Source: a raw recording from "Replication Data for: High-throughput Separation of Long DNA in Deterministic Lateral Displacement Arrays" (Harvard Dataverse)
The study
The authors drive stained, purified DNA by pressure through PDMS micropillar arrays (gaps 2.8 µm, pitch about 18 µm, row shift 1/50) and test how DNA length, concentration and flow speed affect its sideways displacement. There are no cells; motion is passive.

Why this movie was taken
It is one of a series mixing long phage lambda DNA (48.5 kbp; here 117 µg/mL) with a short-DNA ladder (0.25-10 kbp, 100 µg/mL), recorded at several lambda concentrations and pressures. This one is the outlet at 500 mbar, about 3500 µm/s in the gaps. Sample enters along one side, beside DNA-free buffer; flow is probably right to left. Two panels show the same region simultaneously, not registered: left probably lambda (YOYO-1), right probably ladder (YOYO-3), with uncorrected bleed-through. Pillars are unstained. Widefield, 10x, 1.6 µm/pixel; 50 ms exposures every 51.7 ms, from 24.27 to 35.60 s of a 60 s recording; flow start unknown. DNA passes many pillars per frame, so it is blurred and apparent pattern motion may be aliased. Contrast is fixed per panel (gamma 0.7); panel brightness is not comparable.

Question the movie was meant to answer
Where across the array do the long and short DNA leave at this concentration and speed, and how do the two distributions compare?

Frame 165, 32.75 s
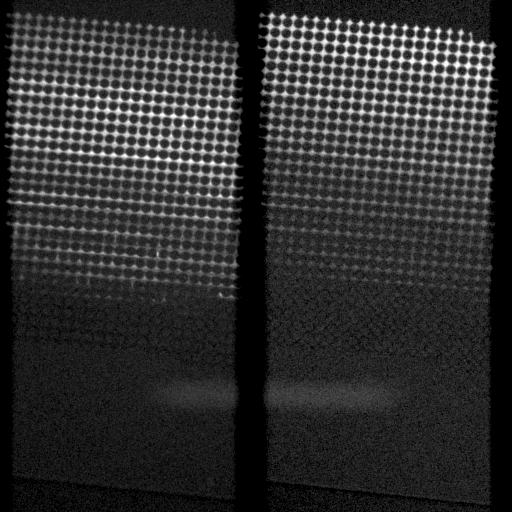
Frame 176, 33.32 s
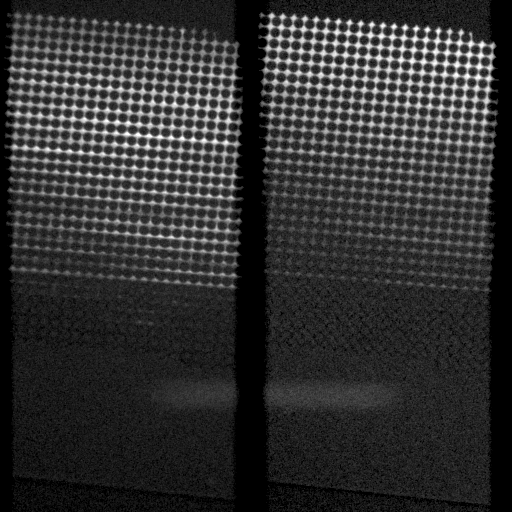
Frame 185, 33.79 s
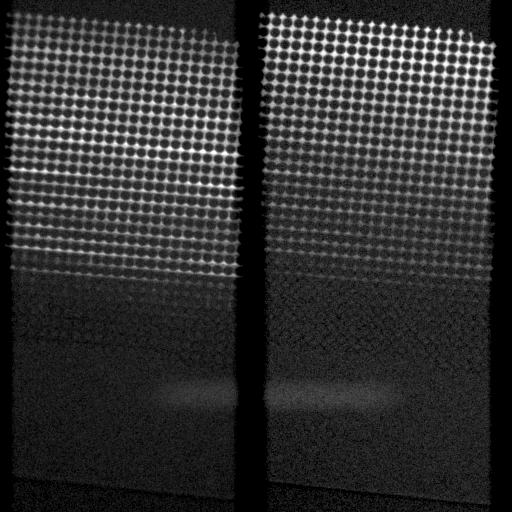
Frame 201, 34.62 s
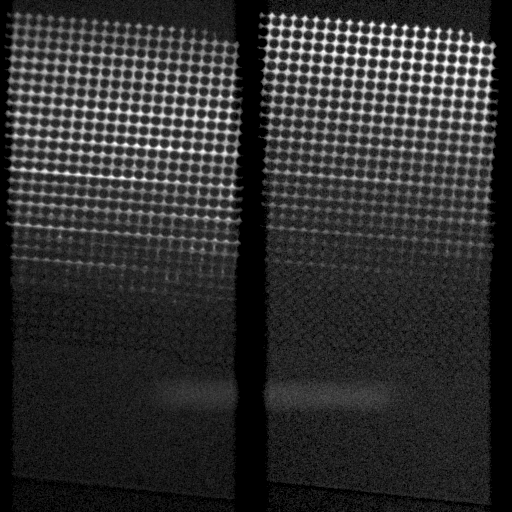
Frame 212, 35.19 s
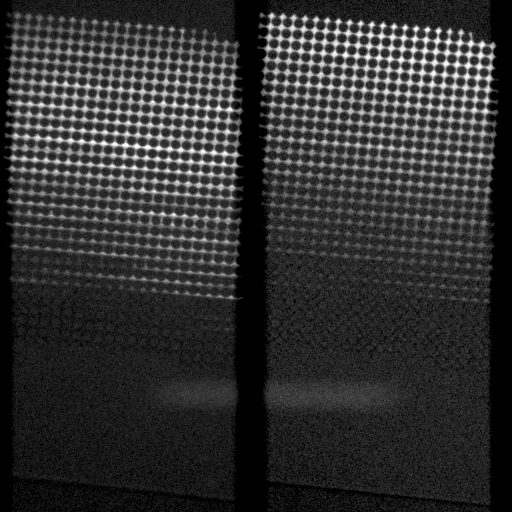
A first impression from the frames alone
DNA bridges neighbouring lanes and stays between pillars while lane focusing fails. Seen: short segments lie across the flow direction between successive pillars, with some hooks and U-shapes, in patches where outer lanes have thinned or lost definition. Similar links appear at 27.17, 28.51 and 30.48 s. Earlier tracking found that a segment keeps its gap for about one or two exposures while lane DNA advances about six pillars, and that a pair flanking one pillar stayed put from 34.56 to 34.62 s. The disturbed patch then moves downstream and lane order returns. Ideal lateral displacement of independent particles predicts no such held, cross-lane state. Inference: entangled or stretched lambda drapes on pillars, or slow recirculating pockets hold it, and either could pass DNA between lanes and degrade sorting. Links may only look commoner where lanes are dim, because bright lanes hide them.

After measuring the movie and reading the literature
DNA slowly crosses between pillars, mostly one way
The short DNA links between pillars are real, but rather than being stuck they drift slowly through the sheltered openings, mostly from the outer lane back toward the sample side, which is the way the tilted array should push fluid, and they were not clearly commoner beside dim lanes.

First, what is missing: the fluid was not tracked and no dilute control was available, so the cause remains inferred.

The first reader saw short DNA segments across the stream, in openings between successive pillars, and read them as bridges held in place while lane focusing fails. The segments are real. Sampling every opening gave 197 events in the outer rows with no matching negative excursions, although nominally DNA-free rows also hold some bright samples. They outlast lane DNA in place: one-frame correlation is 0.36, against -0.01 in the throats.

They are not parked. The outer end lights up before the inner end, by 1.07 frames over 0.4 pitch, in 108 of 108 outer openings and 234 of 234 inner ones, and in both halves of the excerpt. Mismatched openings reach at most 0.69. Eleven per cent of events go against this direction. Injected static blobs give no lag; drifts of 70-105 um/s bracket the data. The quoted pair appears to move from the low end to the high end of its openings.

An ordinary row-shifted array predicts this. Its stepped edges show the channel climbing relative to the pillar rows, so about one fiftieth of lane flux should cross inward at roughly u/50, or 70 um/s (inference). Three of four other movies share the direction; at 2000 mbar, aliasing cannot be excluded. Persistence falls from 5.1 to 1.8 to 1.0 frames from 50 to 500 mbar. "Held" therefore mostly means slow, and lane passage looks like zigzag crossing.

The link to lane failure is not shown. Link rate beside the dimmest outer lanes is 1.16 times that beside the brightest [0.84-1.72]; for inner lanes it is 0.66 [0.47-0.92], the opposite of the proposal. Opening signal barely changes while lanes brighten, so links stand out where lanes are dim. A modest outer-lane effect is not excluded, and lane sharpness was not measured.

Against my reading: crossing is about three times faster than u/50 at 100 mbar, and only doubles to 500 mbar while flow rises 4.6-fold. The ladder panel could not serve as tracer because of bleed-through, and shows little direction at 50 mbar. Exposures of 50 ms blur crossings, and averaging does not exclude brief holds.

The source paper already describes perpendicular stretching and low-flow blobs for single T4 molecules; related work describes gap vortices in denser lambda. What remains is the direction and lifetime of crossing in five recordings, a measured case of a known kind.

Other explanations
1. Draped, hooked or entangled lambda. For: U-shapes; speed rises less than flow; persistence alone cannot exclude short holds before release. Against: static injected blobs give lag 0.06, data 1.07 over 0.4 pitch; 108/108 one-way; lifetime shortens with pressure. About 12% as main cause, about 30% as a minor addition.
2. Closed recirculating vortices. For: gap vortices with DNA build-up and shedding in denser DNA (PMC10893274). Against: net one-way passage at 50-1000 mbar. About 8%; not judged at 2000 mbar.
3. Links cause or follow lane disorder. For: the outer-lane interval reaches 1.72. Against: combined ratio 0.75 [0.52-1.17], inner lane 0.66 [0.47-0.92], event nulls. About 10%. At 2000 mbar the outer lane is brighter 1-2 frames before events (1.35-1.37; null upper bound at the event frame 1.21).
4. Artefact of averaging, blur or aliasing. Mismatched openings give up to 0.69 against 1.00 here, and single openings are visible in raw frames. About 3% here; cannot be rejected at 2000 mbar.

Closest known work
Nearest: PMC9611613 (opened). Same device and series; low-flow blobs and perpendicular stretching of single dilute T4 molecules. What is left as new: direction, persistence and approximate speed of lambda crossing openings in a concentrated sample.
PMC10893274 (opened by passages): lambda 400 ug/mL in unshifted quadratic arrays; stagnation zones and vortices between pillars, DNA accumulation and shedding. Not one-way crossing.
PMC10603618 (opened by passages): vortices and dead-zone washing around triangular pillars.
PMC6110767 (opened by passages): flow lanes with particles below critical size entering pores between obstacles; same crossing principle, sieve-based device, no DNA.

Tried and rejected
Row-averaged lagged correlation of openings with lanes: weak (0.04-0.17), no lead. Event-triggered lanes: null near events; the 100 mbar outer-lane average was unstable from near-zero means. DNA-free rows: contaminated at 50 and 500 mbar. Ladder as tracer: rejected, bleed-through and no clear direction at 50 mbar. Speeds at 1000-2000 mbar: injections at 200-400 um/s give lags 0.07-0.15, unresolvable; direction at 2000 mbar fails the mismatched-opening null. Lags at 50-500 mbar are nearly unchanged without pillar subtraction; at 1000 and 2000 mbar they change (0.32 to 0.54, 0.23 to 0.12 over 0.4 pitch).

